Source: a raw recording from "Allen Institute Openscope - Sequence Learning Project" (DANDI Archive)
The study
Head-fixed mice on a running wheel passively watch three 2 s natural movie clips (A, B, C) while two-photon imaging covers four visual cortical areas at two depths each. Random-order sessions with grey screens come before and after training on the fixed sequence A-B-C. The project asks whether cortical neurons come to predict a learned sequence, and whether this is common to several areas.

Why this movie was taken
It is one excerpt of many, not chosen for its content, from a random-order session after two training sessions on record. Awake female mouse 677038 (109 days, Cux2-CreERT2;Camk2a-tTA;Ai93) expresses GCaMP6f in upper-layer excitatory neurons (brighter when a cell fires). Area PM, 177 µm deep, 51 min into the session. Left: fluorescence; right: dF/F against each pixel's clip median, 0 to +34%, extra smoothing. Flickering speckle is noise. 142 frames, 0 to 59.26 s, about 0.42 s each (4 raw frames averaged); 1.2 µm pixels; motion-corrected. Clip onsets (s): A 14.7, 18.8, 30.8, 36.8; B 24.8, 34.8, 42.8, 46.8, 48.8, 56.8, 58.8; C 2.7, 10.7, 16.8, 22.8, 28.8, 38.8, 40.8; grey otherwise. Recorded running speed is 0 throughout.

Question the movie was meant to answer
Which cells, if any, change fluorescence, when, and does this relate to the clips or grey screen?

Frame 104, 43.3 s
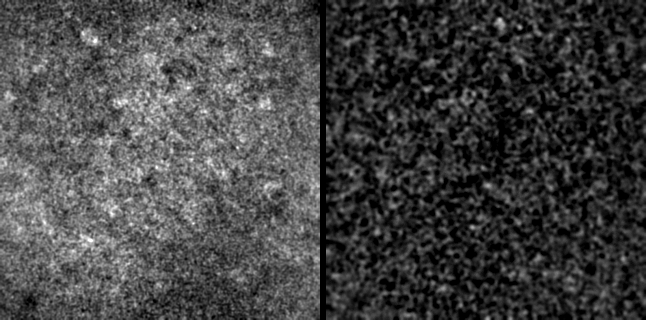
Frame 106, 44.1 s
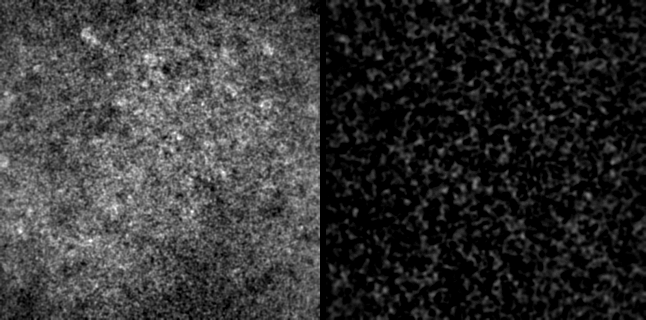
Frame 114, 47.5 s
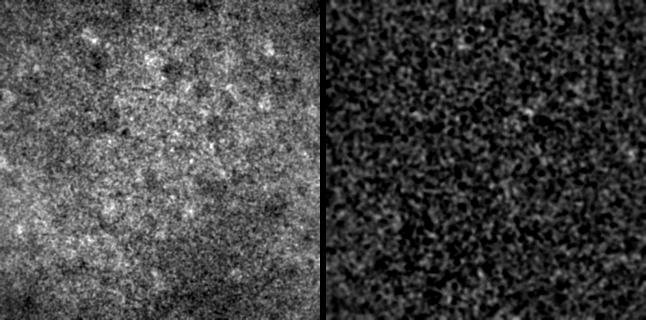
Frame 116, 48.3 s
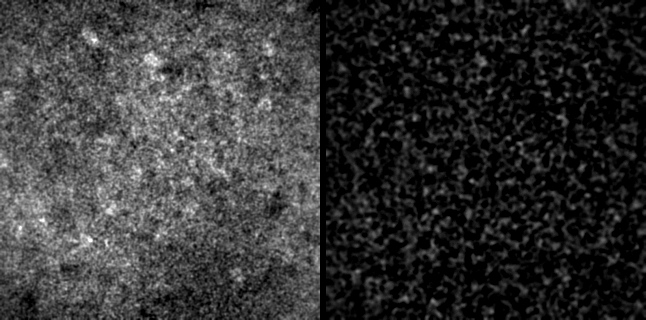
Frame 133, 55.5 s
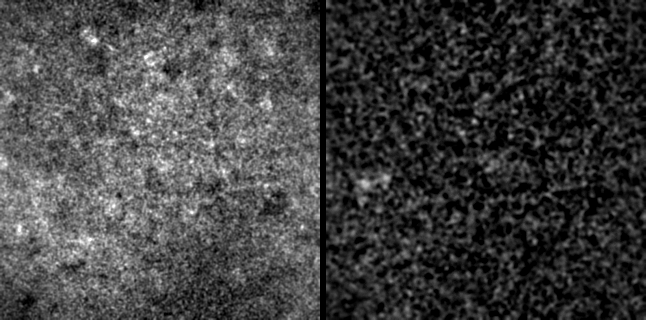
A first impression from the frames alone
A small structure fires at the end of clip B whatever follows. Seen: the same spot brightens at 36.6-37.0, 45.0, 48.8-49.2, 50.9 and 58.8 s, at five of six B endings, and is noted at no other time. A, grey or B follows these endings, so prediction of one particular next clip does not fit. Inference: it responds to late-B content or to B's offset. The only miss is the first B (ending 26.8 s). The 0.42 s averaging cannot separate late content from offset. In the later session described in the notes, a spot at the matching place fired after four of five B endings.

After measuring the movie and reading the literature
A tiny cortical spot marks one clip's end
In one mouse's visual cortex, a speck a few micrometres wide lit up around the end of one film clip, at 9 of its 11 endings in two recordings a week apart and at no other time in them; an earlier training recording did not clearly show it.

What cannot be decided comes first. Whether this structure answers B's last frames or B's disappearance needs full frame rate and cut or lengthened clips, which are not available, and the training recording does not support a stable response across all three sessions.

What is seen is firm. One compact structure in upper-layer PM brightens at five of six B endings and at no other time in the minute. It is smaller than the ring-shaped somata around it, so I infer a neurite or the edge of a cell. In the same mouse a week later, registration predicts its place to within a pixel, and four of five B endings fire, again with nothing elsewhere. That makes nine of eleven endings, in one structure of one mouse. Shifting the trace never reproduces the match, and relabelling endings over the whole field gives an equally good structure in 0 and 1 of 1000 draws. The first reader knew of both sessions, so the second is not a blind replication; the field-wide test within each movie covers the selection.

Processing is unlikely to have made it. Motion and mean brightness do not change in event frames. Subtracting each pixel's median cannot create events at chosen times, and they are present in the fluorescence panel. Averaging four frames does blur the onset, which is why the mean fitted latency runs from -0.12 to +0.18 s depending on the time convention. The excerpts are one minute each, so rare firing elsewhere in the sessions is not excluded.

The ordinary explanation fits best: narrow tuning to a moment of a natural movie, or a clip-specific offset response. Other endings are silent, and clips before and after vary across hits. Anticipating C is unlikely, since C itself does not excite the spot, although the reader's reason for rejecting it was incomplete.

Against a wider claim: two of eleven endings were missed. In the first training session the best-matched structure exceeds z 3.5 at none of ten B endings and fires strongly once at an A ending, although events of the usual size would have shown. A neighbour five pixels away fires late in B there. Learning, running, depth or a mistaken match could explain this. No comparable unit appeared in three movies of two other mice, but the PM survey found no locked structure at all.

Nearest known work is the sparse, stable movie episodes of V1 (PMC8397750) and narrow movie fields in AM-PM (PMC10619982). What remains new is one clean example in a small PM structure at a clip's end, and a hint, from two cases, that a following C weakens it.

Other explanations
Chance or picking among many sparse events: p below 0.005. The later session was known to the first reader, so it is not independent of how the spot was chosen; the field-wide permutations within each movie allow for that. Motion or brightness artefact: about 0.01. Generic change response: about 0.01. Anticipation of learned C: about 0.05. The reader's argument is incomplete, because anticipation need not depend on what actually follows; but C onsets not preceded by B evoke nothing. Signal of an unexpected follower: about 0.1 (overlaps the offset account; see novel_case). Several structures merged: about 0.03 in the two random sessions; a real risk in the training movie, where a neighbour 5 px away fires late in B at 6 of 10 endings.

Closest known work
Nearest: PMC8397750 (opened, passages read): mouse V1 neurons answer repeated natural movies with sparse, precise episodes, stable in time but variable in gain over weeks. Same: narrow, repeatable event kept for a week, with misses. Differs: V1, somata, no random clip order or clip end. PMC10619982 (opened, passages read): 97% of AM-PM neurons are movie-tuned, with fields down to tens of ms; differs: spikes, one movie, no tracking. PMC8397766 (opened, passages read): movie responses drift across sessions in V1; relevant to the training-session absence. PMC10849505 (opened, passages read): after sequence training more V1 cells peak near element transitions, omission raises activity, substitution does not; differs: gratings in V1. PMC10192216 (not opened, abstract): tracked somata and apical dendrites over days. Left as new: one small PM structure tied to one clip's end under random order, found again a week later.

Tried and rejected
Training movie: a neighbour at (75.5,95.4) fires late in B and could pass as a repeat, but registration (80.4,93.5; r 0.62) points to a structure at (80.9,93.1) whose one large event was at the end of an A clip (52.5 s). An event of the usual size would have been seen there: noise is 3.9% dF/F against 3.8% in the other two movies, where events are 20-35%. Its weak clipped averages after A (1.15) and B (1.02) against C (-0.27) are not significant for B (shift p 0.12). Frame-time convention unresolved by onset-locked structures. The satellite did not clearly recur. The first shift test (0.75%) included near-zero shifts and is replaced by a check. A pooled estimate (7.7e-9) treats endings as exchangeable and is not used.

